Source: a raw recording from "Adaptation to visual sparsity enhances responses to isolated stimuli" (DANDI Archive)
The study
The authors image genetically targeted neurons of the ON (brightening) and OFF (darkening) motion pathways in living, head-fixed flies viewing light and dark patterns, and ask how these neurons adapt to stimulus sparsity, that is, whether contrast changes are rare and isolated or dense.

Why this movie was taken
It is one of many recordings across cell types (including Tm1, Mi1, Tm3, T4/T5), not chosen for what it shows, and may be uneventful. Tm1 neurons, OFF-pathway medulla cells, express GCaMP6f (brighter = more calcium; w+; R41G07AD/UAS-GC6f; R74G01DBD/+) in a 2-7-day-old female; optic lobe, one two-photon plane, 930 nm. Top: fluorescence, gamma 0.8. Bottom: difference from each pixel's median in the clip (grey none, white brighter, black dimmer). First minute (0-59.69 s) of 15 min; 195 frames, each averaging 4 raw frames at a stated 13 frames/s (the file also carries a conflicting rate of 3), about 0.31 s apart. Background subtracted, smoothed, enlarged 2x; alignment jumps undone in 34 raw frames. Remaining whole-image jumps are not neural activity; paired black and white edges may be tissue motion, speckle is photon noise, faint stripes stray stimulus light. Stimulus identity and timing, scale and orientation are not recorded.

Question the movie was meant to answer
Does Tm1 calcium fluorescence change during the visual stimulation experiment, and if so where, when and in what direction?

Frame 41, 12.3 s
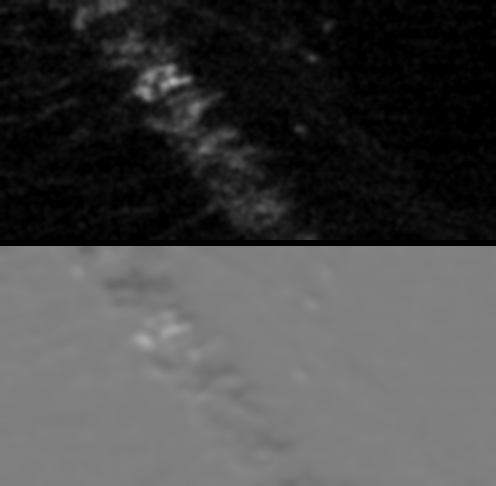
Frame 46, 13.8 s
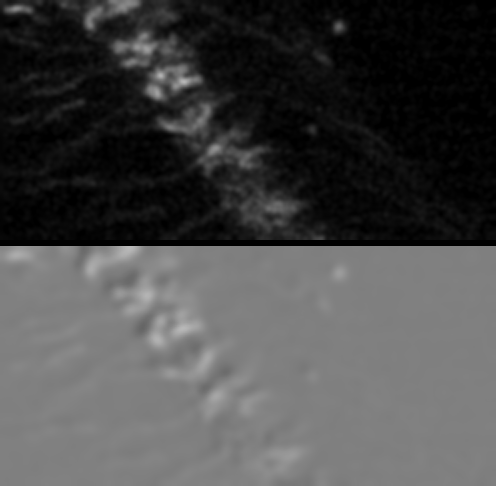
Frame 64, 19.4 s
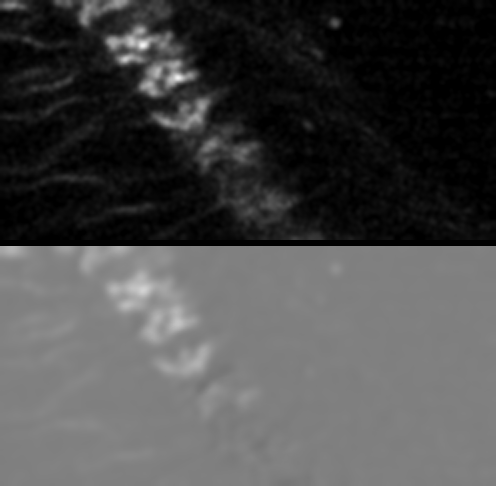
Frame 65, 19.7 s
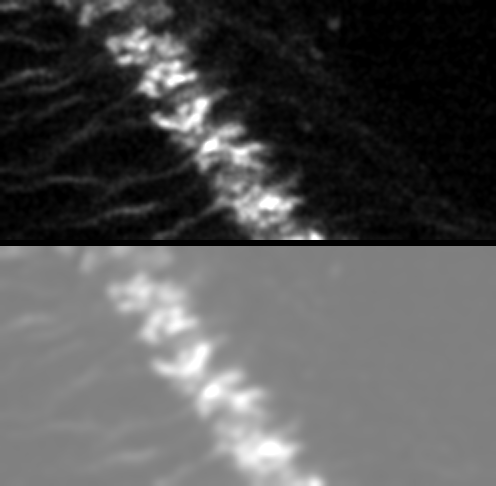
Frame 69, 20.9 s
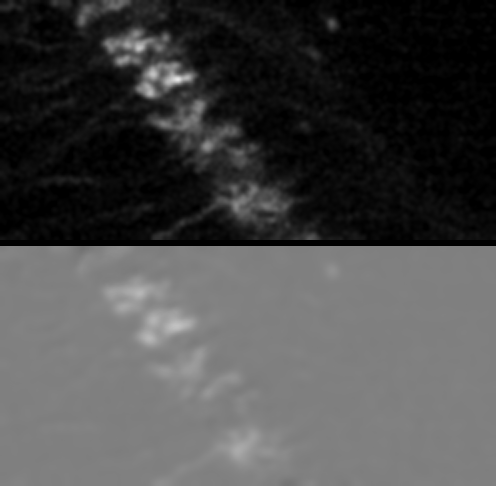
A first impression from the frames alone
Shared response strength seems to repeat every four passes (about 24 s): weak, moderate, strong, strong. The notes establish that sweep direction alternates, but not that strength follows a longer cycle. Frames and notes together give: 7.4 s weak, 13.2-13.5 s moderate, 19.7 s strong, 25.5 s strong, 32.0-32.3 s weak, 37.8 s moderate, 44.0 s strong, 49.5-49.8 s strong, 56.0-56.3 s weak again. Passes in one direction therefore differ from the next pass in that direction and resemble the one after it. Inference: the stimulus may have four conditions, such as two directions by two contrasts or pattern types. A two-cycle alternation in Tm1 gain is possible but less likely. Steady adaptation or bleaching would give a monotonic trend instead. Only two full cycles are seen, strength is judged by eye, and the 49.5-49.8 and 56.3 s frames are known here only from the notes.

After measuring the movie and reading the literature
Four-pass cycle is probably light versus dark sweeps
In one fly, neurons tuned to darkening respond weakly to two sweeps of a moving pattern and strongly to the next two, while brightening-tuned cells in a second fly do the opposite on the same schedule (and partly so in a third), so the cycle most likely reflects light and then dark patterns on the screen.

The stimulus file, the rest of the 15 min, and a second Tm1 fly with this rhythm were not available, so the cause below is inferred.

A signal sweeps along the Tm1 band about every six seconds and reverses direction each time. The first reader saw a longer cycle in sweep strength. In this one fly that is right: over nine passes peak dF/F is 1.01, 1.46, 3.10, 3.99, 1.97, 1.57, 3.63, 4.38, 1.64, all four strong passes exceed all five weak ones, and 7 of 7 boxes agree, with ratios of 1.9-3.0. Autocorrelation is 0.82 at 24.3 s. The 'weak then moderate' step reverses in the second cycle, so the order is weak, weak, strong, strong. Some single-box integrals do not separate.

Processing is unlikely to have produced it. Clipping understates strong passes; the cycle survives in unsaturated pixels and the unregistered panel; window means, which depend less on the 0.31 s frame averaging, still separate; the Tm1 baseline does not cycle.

Two movies of ON-pathway cells from other flies share the rhythm. Tm3, also filmed from time zero, has the same 24.3 s period; Mi1 has 24.0 s and aligns to within about a second once its clip offset is added. Tm3 is weaker on the Tm1-strong passes in 8 of 8 blocks with each of three baselines, though its passes do not always separate fully (local dF/F p = 0.087) and its rank correlation with Tm1 is weak. Mi1 is lower in total brightness on those passes in 8 of 8 blocks, but mostly because its baseline cycles: with local dF/F only 1 of 8 blocks is inverted. The transient inversion therefore rests mainly on one Tm3 fly.

Because Tm1 prefers darkening and Tm3 brightening (established knowledge), I infer light in two directions, then dark in two directions: stimulus origin about 93%, polarity about 80%. A contrast-strength cycle (12%) should move both classes together. Edges or bars is open: Tm3 lags about 0.3 s on inferred dark passes, Mi1 does not. The weak Tm1 response on inferred light passes may be a trailing edge, or the response to sparse light that the abstract reports.

The nearest opened paper, PMC8371135, reports Tm1 responses to OFF but not ON bars. Opening with moving ON and OFF edges is reported practice in PMC13211874. Three other movies, two of them Tm1, carry different rhythms and test nothing here. The finding is real in this fly and ordinary.

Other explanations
1. Two directions by two contrast strengths or pattern types without polarity reversal: fits Tm1 alone and Mi1 local dF/F; opposed by Tm3 going the other way in 8 of 8 blocks. About 12%.

2. Intrinsic two-cycle alternation of Tm1 gain: opposed by the same period and phase in a Tm3 fly and a Mi1 fly, and by Tm3's opposite sign. About 3%.

3. Behavioural state: would not be expected to align across flies; behaviour not recorded. About 2%.

4. Sampling, saturation, focus, registration or bleaching: 7 of 7 boxes, five measures, unsaturated and unregistered checks. About 2%.

5. Edges versus bars (within the main explanation): unresolved. Tm3 same-direction half-rise intervals alternate 12.5 and 11.9-12.0 s, so Tm3 is about 0.3 s late on inferred dark passes, as a trailing bright edge would give. Mi1 shows no alternation, and Tm1 half-rise and centroid disagree in sign.

6. Why Tm1 responds at all on inferred light passes: trailing dark edge, screen reset, or the positive response to sparse light in the source abstract. Not separable.

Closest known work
Nearest opened paper: PMC8371135 (passages opened). GCaMP6f in Tm1, Tm2, Tm4 and Tm9 axon terminals; all respond positively to OFF bars, and Tm1 did not respond to ON bars. Same: Tm1's OFF preference. Differs: here Tm1 also responds, at about a third to a half the size, on passes inferred to be light. That is covered in general terms by the source abstract (record opened), so nothing clearly new is left beyond the schedule.

PMC13211874 (passages opened): T4/T5 recordings always started with ON and OFF edges moving in four directions, for ROI selection. Same: polarity-by-direction opening stimulus as ordinary practice. Differs: another paper, T4/T5, four directions.

PMC5737883 (passages opened): background on ON and OFF pathway inputs; not a direct match.

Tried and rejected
Bleaching or baseline trend: no Tm1 baseline cycle. Saturation: unsaturated pixels keep the cycle. Registration: left 400 px of the unregistered panel keeps it. Direction: opposite-direction neighbours have like strength. Speed: similar slopes in 7 of 9 passes, two discordant. Tm1 772 and 920 as replicates: different time courses, not tests. My first version leaned on Mi1 as an equal second witness; the baseline check shows that its inversion is largely tonic, so it now counts as partial, and polarity is lowered from 90 to 80%. Bar-versus-edge latency: Tm3 positive, Mi1 null, Tm1 ambiguous.

